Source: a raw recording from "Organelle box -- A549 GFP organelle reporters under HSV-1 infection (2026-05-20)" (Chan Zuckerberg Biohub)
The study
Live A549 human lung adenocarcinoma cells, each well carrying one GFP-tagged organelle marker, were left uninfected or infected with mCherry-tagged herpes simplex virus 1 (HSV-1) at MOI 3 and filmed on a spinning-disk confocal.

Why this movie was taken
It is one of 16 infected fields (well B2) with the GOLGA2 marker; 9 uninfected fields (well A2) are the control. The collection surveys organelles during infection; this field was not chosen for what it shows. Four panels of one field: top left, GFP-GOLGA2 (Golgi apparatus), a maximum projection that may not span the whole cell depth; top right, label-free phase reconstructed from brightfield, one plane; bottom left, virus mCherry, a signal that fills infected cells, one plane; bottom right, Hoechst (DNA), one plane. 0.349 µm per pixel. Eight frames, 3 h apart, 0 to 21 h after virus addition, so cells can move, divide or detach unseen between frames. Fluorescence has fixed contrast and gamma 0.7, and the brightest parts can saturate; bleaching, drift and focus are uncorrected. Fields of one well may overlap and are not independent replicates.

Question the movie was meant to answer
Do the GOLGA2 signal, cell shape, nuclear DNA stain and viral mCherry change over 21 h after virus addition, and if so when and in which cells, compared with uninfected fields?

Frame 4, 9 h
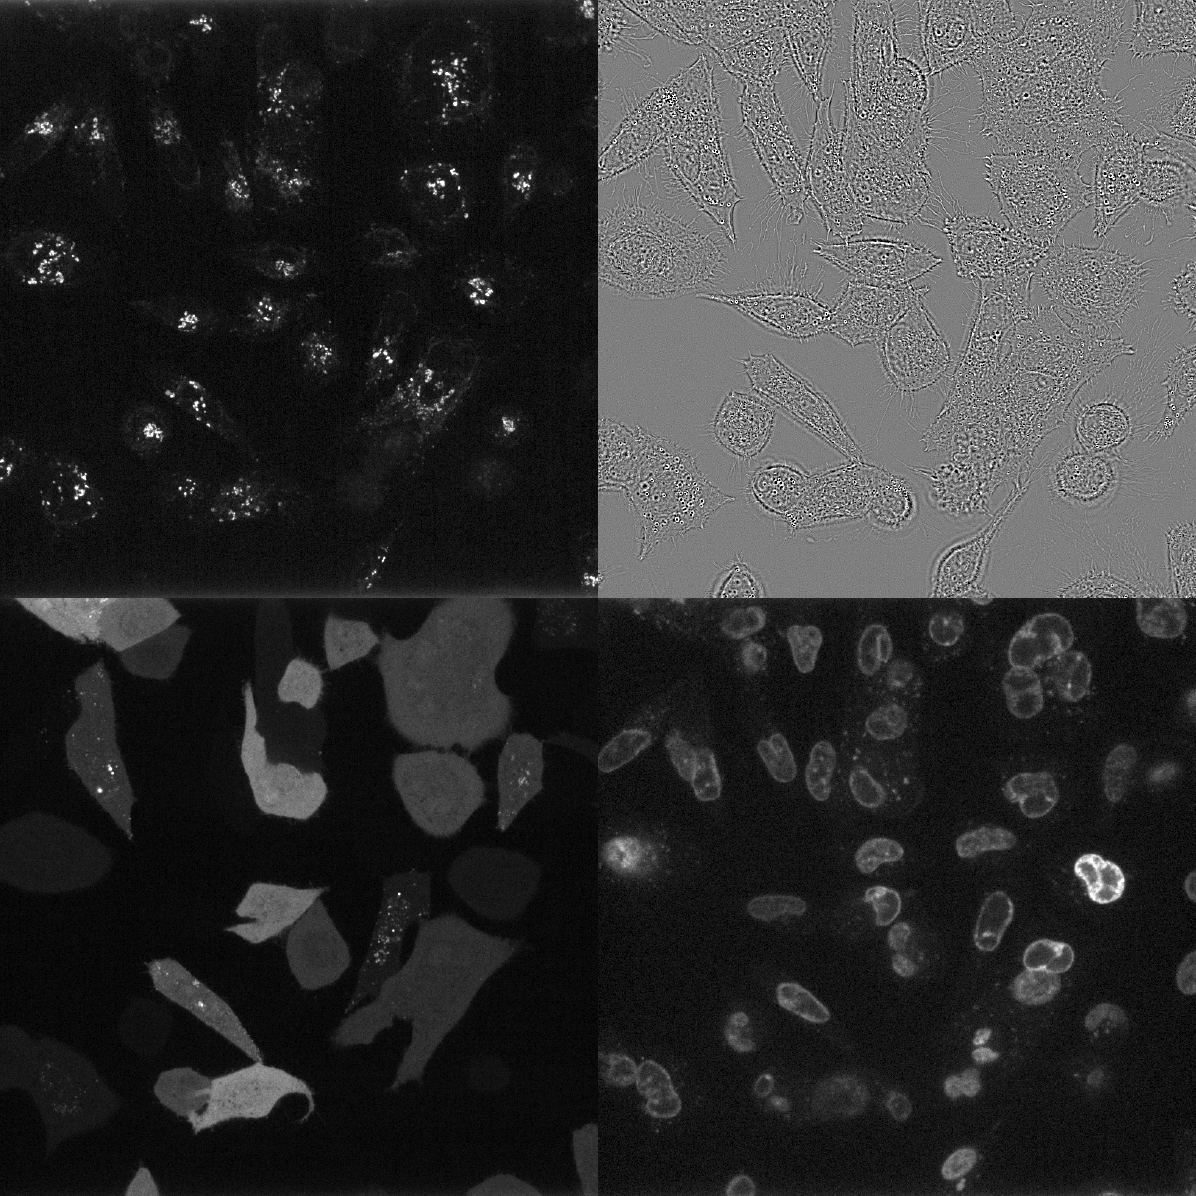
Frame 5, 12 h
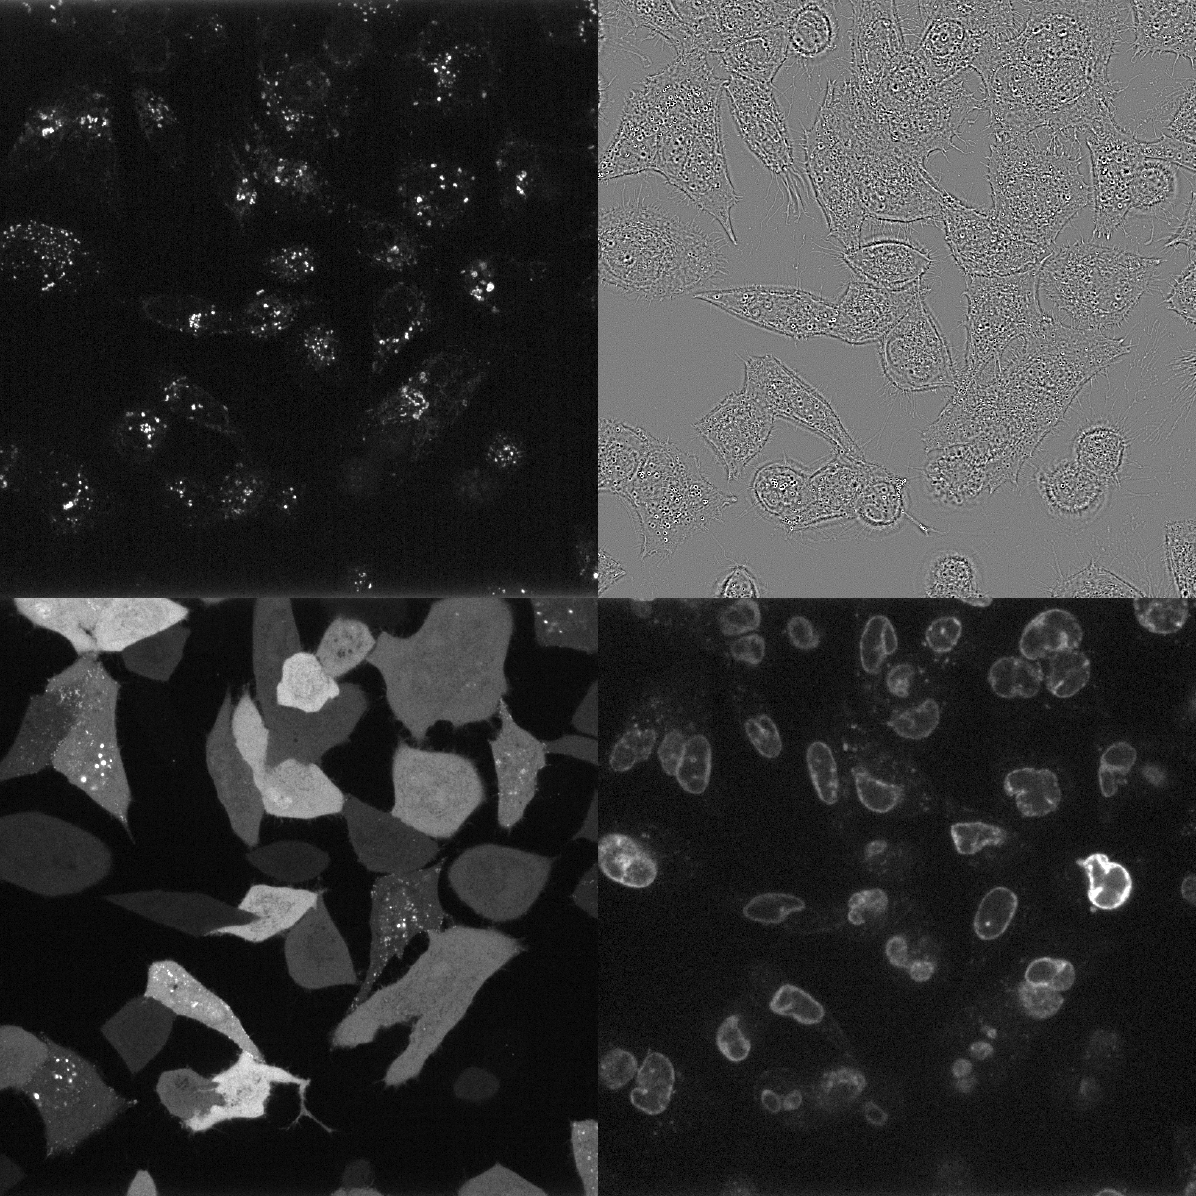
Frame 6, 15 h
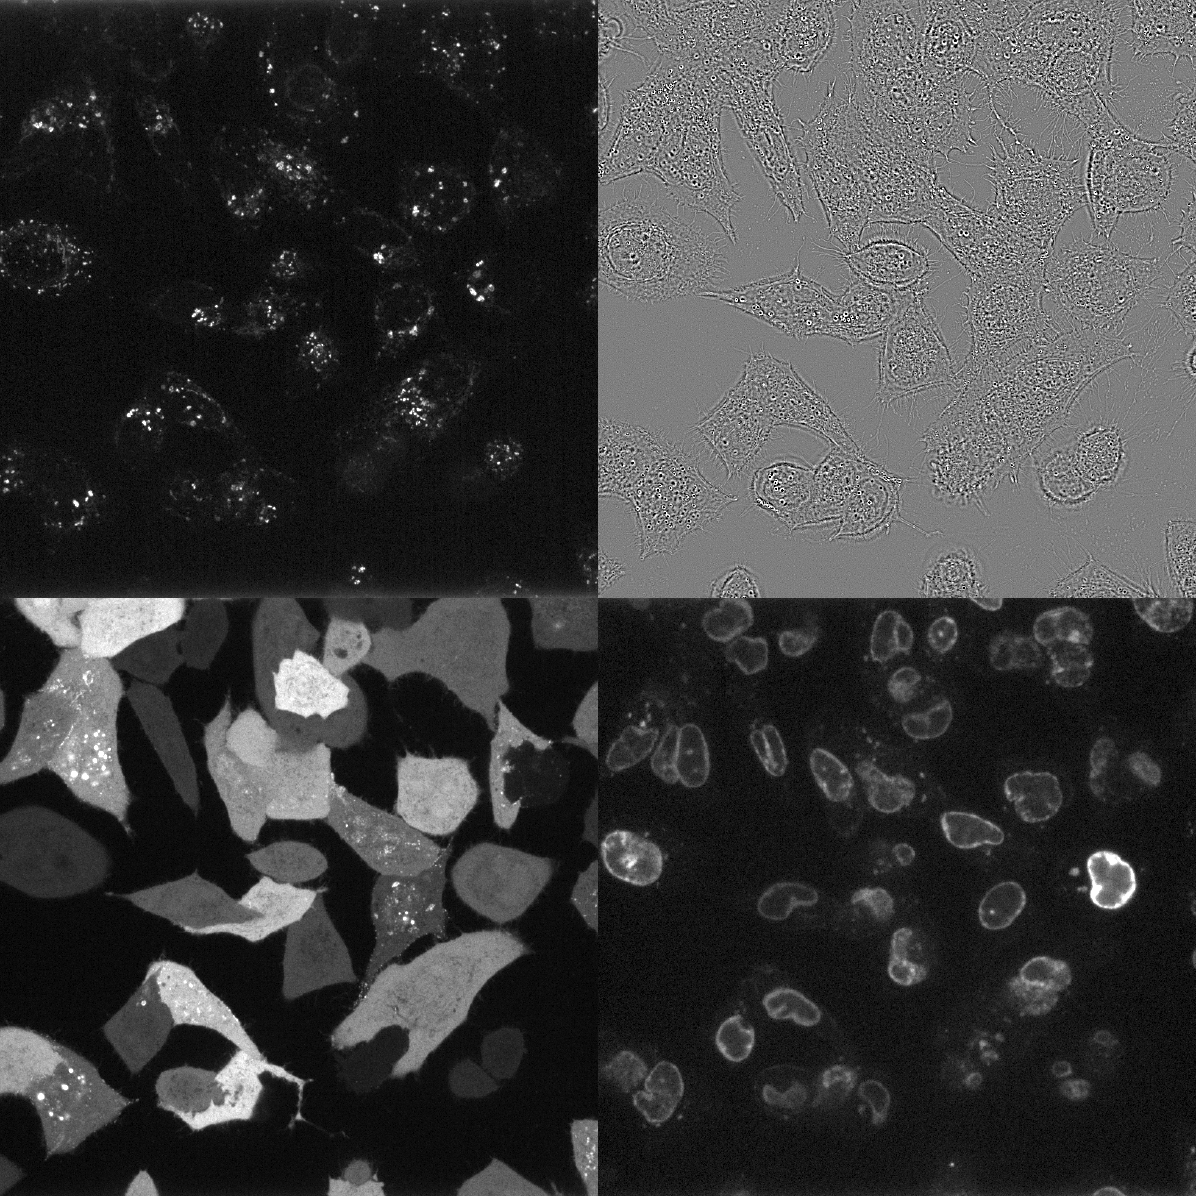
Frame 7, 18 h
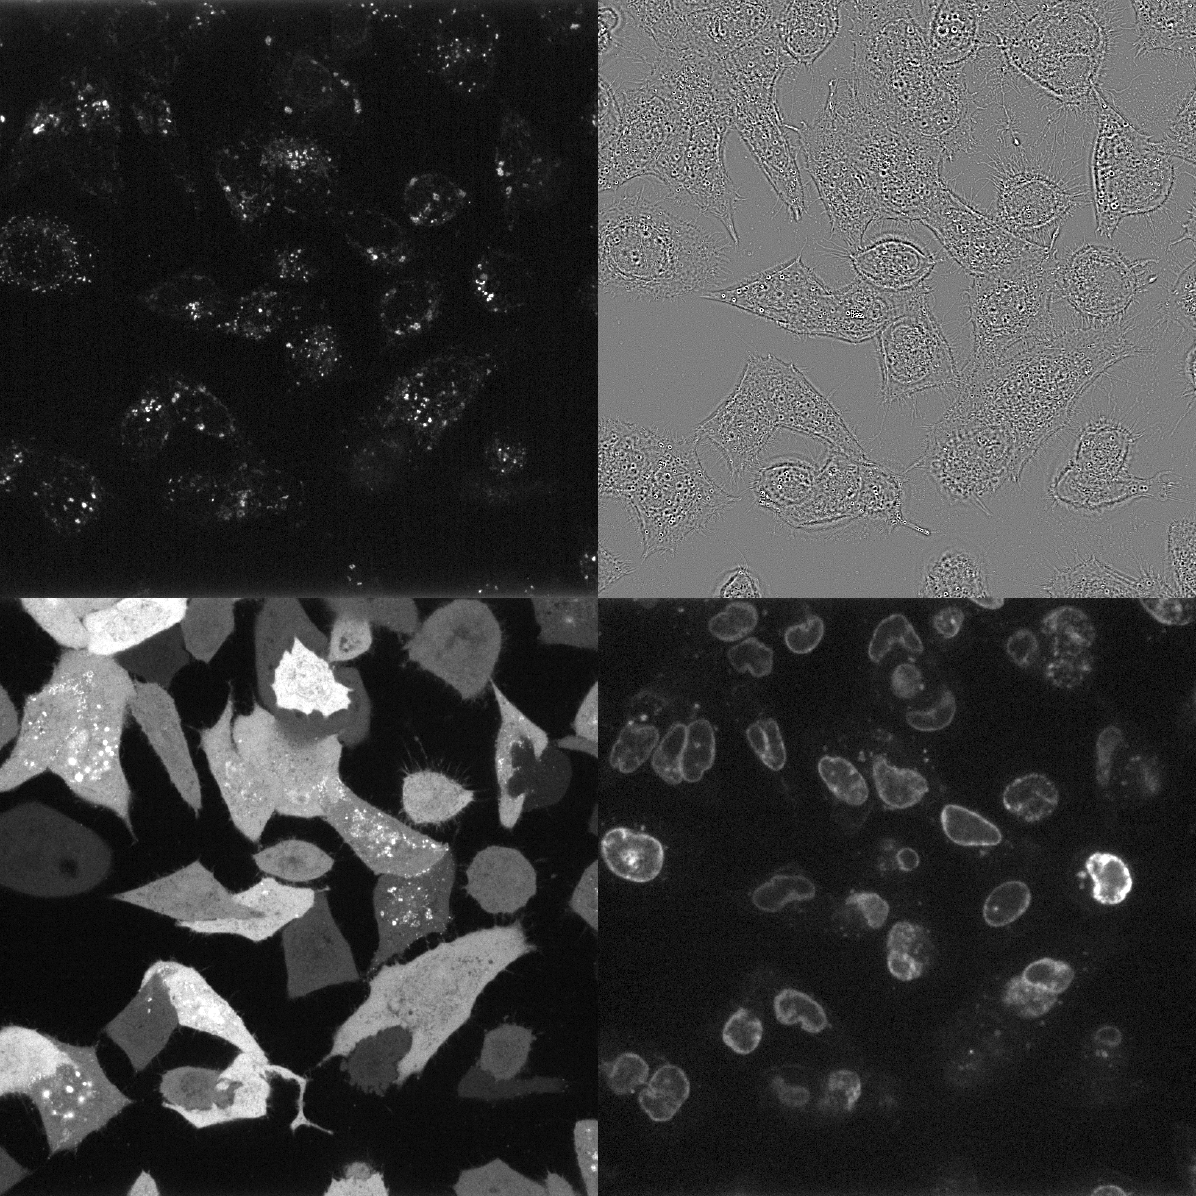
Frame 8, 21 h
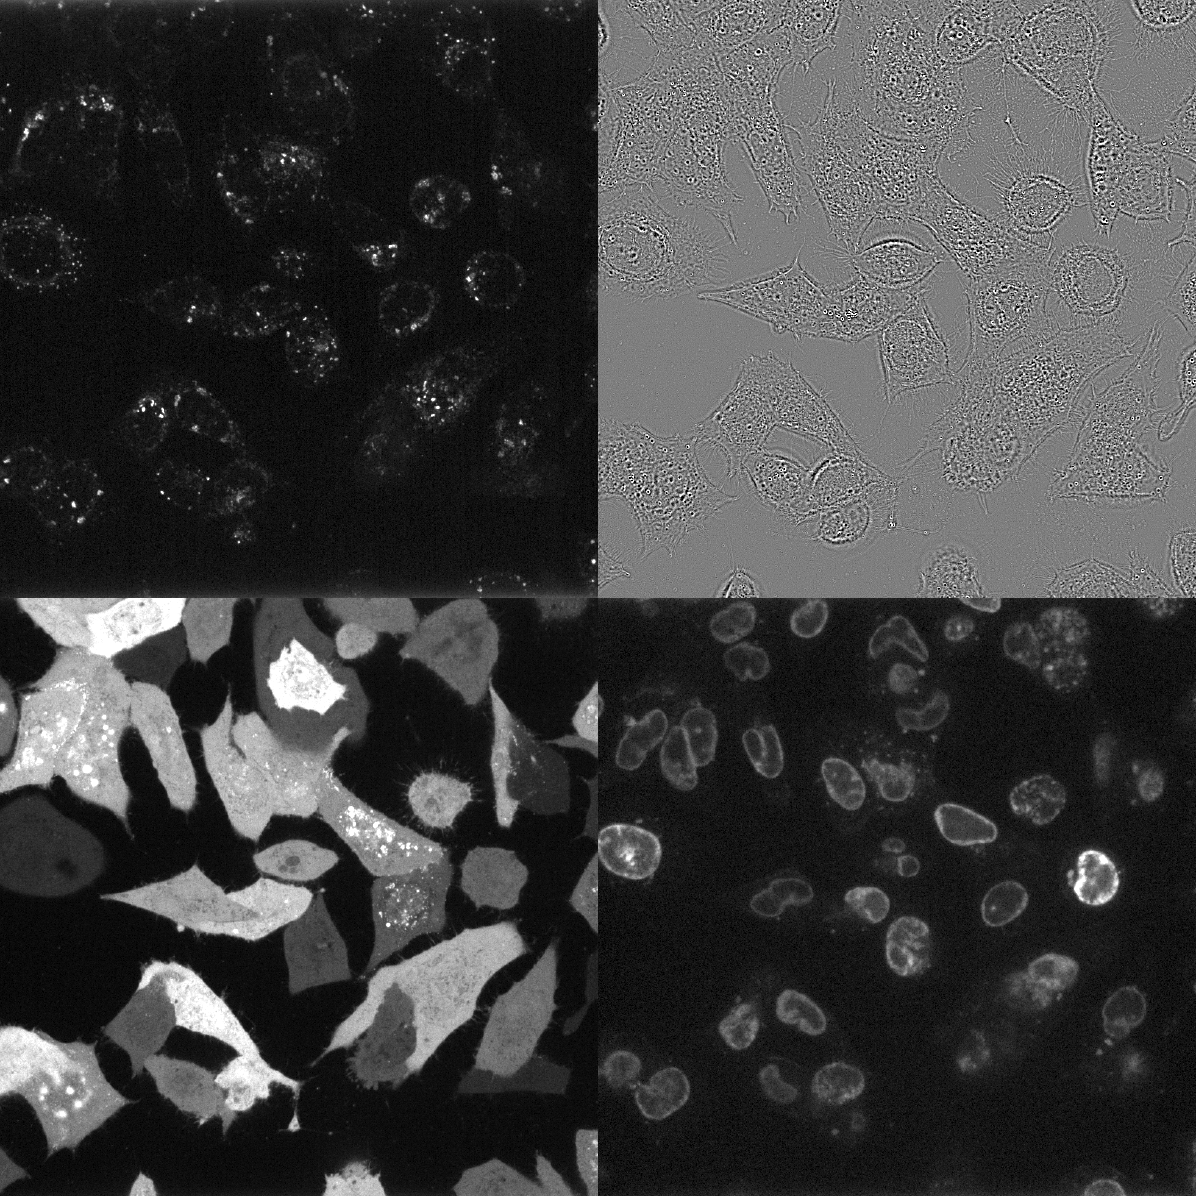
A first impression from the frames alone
The mCherry-puncta state may appear next in cells touching a cell that already has puncta. Seen: at 9 h puncta are prominent in one upper-left cell and in the dim, speckled cell right of centre. By 15 h an upper-left neighbour and the strap-shaped cell, which was smooth at 12 h and touches the speckled cell, also contain puncta. Many other cells of similar or greater brightness stay smooth. The notes record the puncta but not this neighbour pattern. Inference: puncta may be taken up from neighbours as released viral particles, vesicles or debris, or neighbours may share a cell state or have been infected together. Two cases can easily arise by chance in a crowded sheet.

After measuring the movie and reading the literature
Red viral spots: spread between neighbours not shown
In about a quarter of herpes-infected cells (35 of 135) the red viral signal gathers into bright spots, some of them over the nucleus, and we could not show that touching a spotted cell makes a neighbour become spotted.

Said first: the tests that would show transfer between cells cannot be run on these movies, and the permutation tests that could be run disagree.

The first reader saw mCherry puncta in two cells and then in cells touching them. The puncta are real: abundant from 9 h here and in three other infected fields, absent at those times from the uninfected field opened. By 21 h, 35 of 135 mCherry-positive nuclei had reached three nuclear spots.

The order was seen in one of two places. The strap-shaped cell has almost no mCherry at 9 h, a smooth fill at 12 h and puncta at 15 h, beside a cell speckled since 9 h. In the upper-left pair, raised gain shows the supposed recipient already spotted at 9 h, before it fills and in the same frame in which the supposed source passes three spots. A large cell touching the speckled cell stays almost smooth.

Across four fields, punctate cells are not significantly clustered at 12, 15 or 21 h. Late-onset cells beside punctate cells are punctate in 6 of 14 cases, against 25 of 85 (p=0.17); a planted 15% effect would usually be missed. Against this reading, all eight onset scores lean towards a neighbour effect and five pass an uncorrected p<0.05, the strongest 9 onsets vs 3.1 expected. That score includes a rim where a neighbour's edge spots can be counted, and review of a similar set found several false events. Weak contagion is therefore open.

Where are the spots? At 12 h, 197 of 478 lie over nuclei. In this field that exceeds a local reshuffle at 9, 12, 15 and 21 h, but it is not significant in 6 of the other 12 field-times. So some spots are probably nuclear foci made by the cell; the rest are of unknown nature. Own timing is only suggestive: 25 of 33 cells are within 3 h of their mCherry onset, against 22.0 by chance.

Could processing create this? mCherry is a single plane, not a projection, so a spot above or below a nucleus may look nuclear and puncta may enter or leave focus. The 3 h interval can hide or reverse order. Bright cells saturate late and can hide spots. Two places were picked from a crowded sheet. None of these would create spots absent from the uninfected field.

Particle transfer to a neighbour followed by nuclear signal (PMC10883806) and nuclear foci of tagged capsid protein (PMC3432071) are published. The cause here, and what carries the mCherry, are untested.

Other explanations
(1) Uptake from a neighbour of particles, vesicles or debris; about 10-15% as the cause in the two cells, and it may explain some of the 59% non-nuclear spots. For: spots along shared edges; a B_2_9 object has spots with almost no fill; upper-left neighbour has spots before fill. Against: in main, spots over nuclei exceed chance; a touching cell stays smooth.
(2) Secondary infection by the neighbour; about 20-25% for the strap. For: its expression starts at 12 h, after the speckled cell is punctate. Against: onset is staggered anyway (62 cells at 9 h, 21 at 12 h, 13 at 15 h); late-onset cells beside punctate cells are punctate in 6 of 14 vs 25 of 85, p=0.17.
(3) Shared state, sister cells, or co-infection by a virus variant; untested.
(4) Chance adjacency and segmentation error: several of 9 reviewed 'exposed onsets' were two nuclei of one cell, nuclear fragments, already speckled cells or neighbour-edge spots.
(5) Autofluorescence or camera artefact: no support in the uninfected field opened.
(6) GOLGA2-GFP bleed-through: unlikely; pixel correlation in named nuclei -0.08 to 0.16.

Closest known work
PMC10883806 (opened, passages read), nearest: live imaging of HSV-1 with mRFP-VP26 shows particle clusters at cell junctions, transfer of a bolus to an uninfected neighbour at about 14 hpi, and nuclear signal in the recipient about 4 h later. Same: neighbour sequence and edge spots. Differs: transfer was seen directly at 60 s intervals; here 3 h snapshots.
PMC3432071 (opened, passages read): tagged VP26 forms nuclear aggregates in a fraction of cells that grows with time (25% of nuclei at 6 h, 70% at 10 h for one construct). Same: foci in a subset. Differs: known capsid fusion; here the tag is unknown and a whole-cell fill coexists.
PMC5671993 (not opened, abstract only): HSV-1 expression onset varies by more than 3 h between cells.
Left as new: only that puncta occur in a subset of A549 cells with this unnamed mCherry virus.

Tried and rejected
ONSET-PERMUTATION, all scores with Voronoi neighbours (observed vs expected exposed onsets, field-frame p / frame-level p). Nuclear >=2: 38-70 px 6 vs 3.6, 0.116/0.07; 38-95 px 14 vs 9.2, 0.03/0.018. Nuclear >=3: 3 vs 2.1, 0.345/0.314; 9 vs 5.4, 0.053/0.086. Nucleus plus 12-px rim >=3: 9 vs 3.1, <0.001 both; 15 vs 9.4, 0.018/0.018. Rim >=4: 6 vs 2.8, 0.038/0.058; 12 vs 7.5, 0.038/0.058. All 8 lean towards the first reader's idea and 5 pass field-frame p<0.05. They are overlapping, uncorrected scores; the rim can count a neighbour's edge spots. The event review was of a similar but unfiltered set (rim >=3, within 65 px, 9 vs 3.8, p=0.004), so it does not directly dismiss these.
POWER: planted added onset of 15, 30, 50% was detected in 30, 67, 98% of runs.
CORRECTED: the first version's claim that spots are mostly nuclear, and that timing strongly favours the cell's own clock, did not survive a check. It also said 1 of 19 early onsets had a punctate neighbour; the list shows 2. First density ratios (mask included background) and the first speckled-cell lookup (wrong nucleus) were replaced in a check.

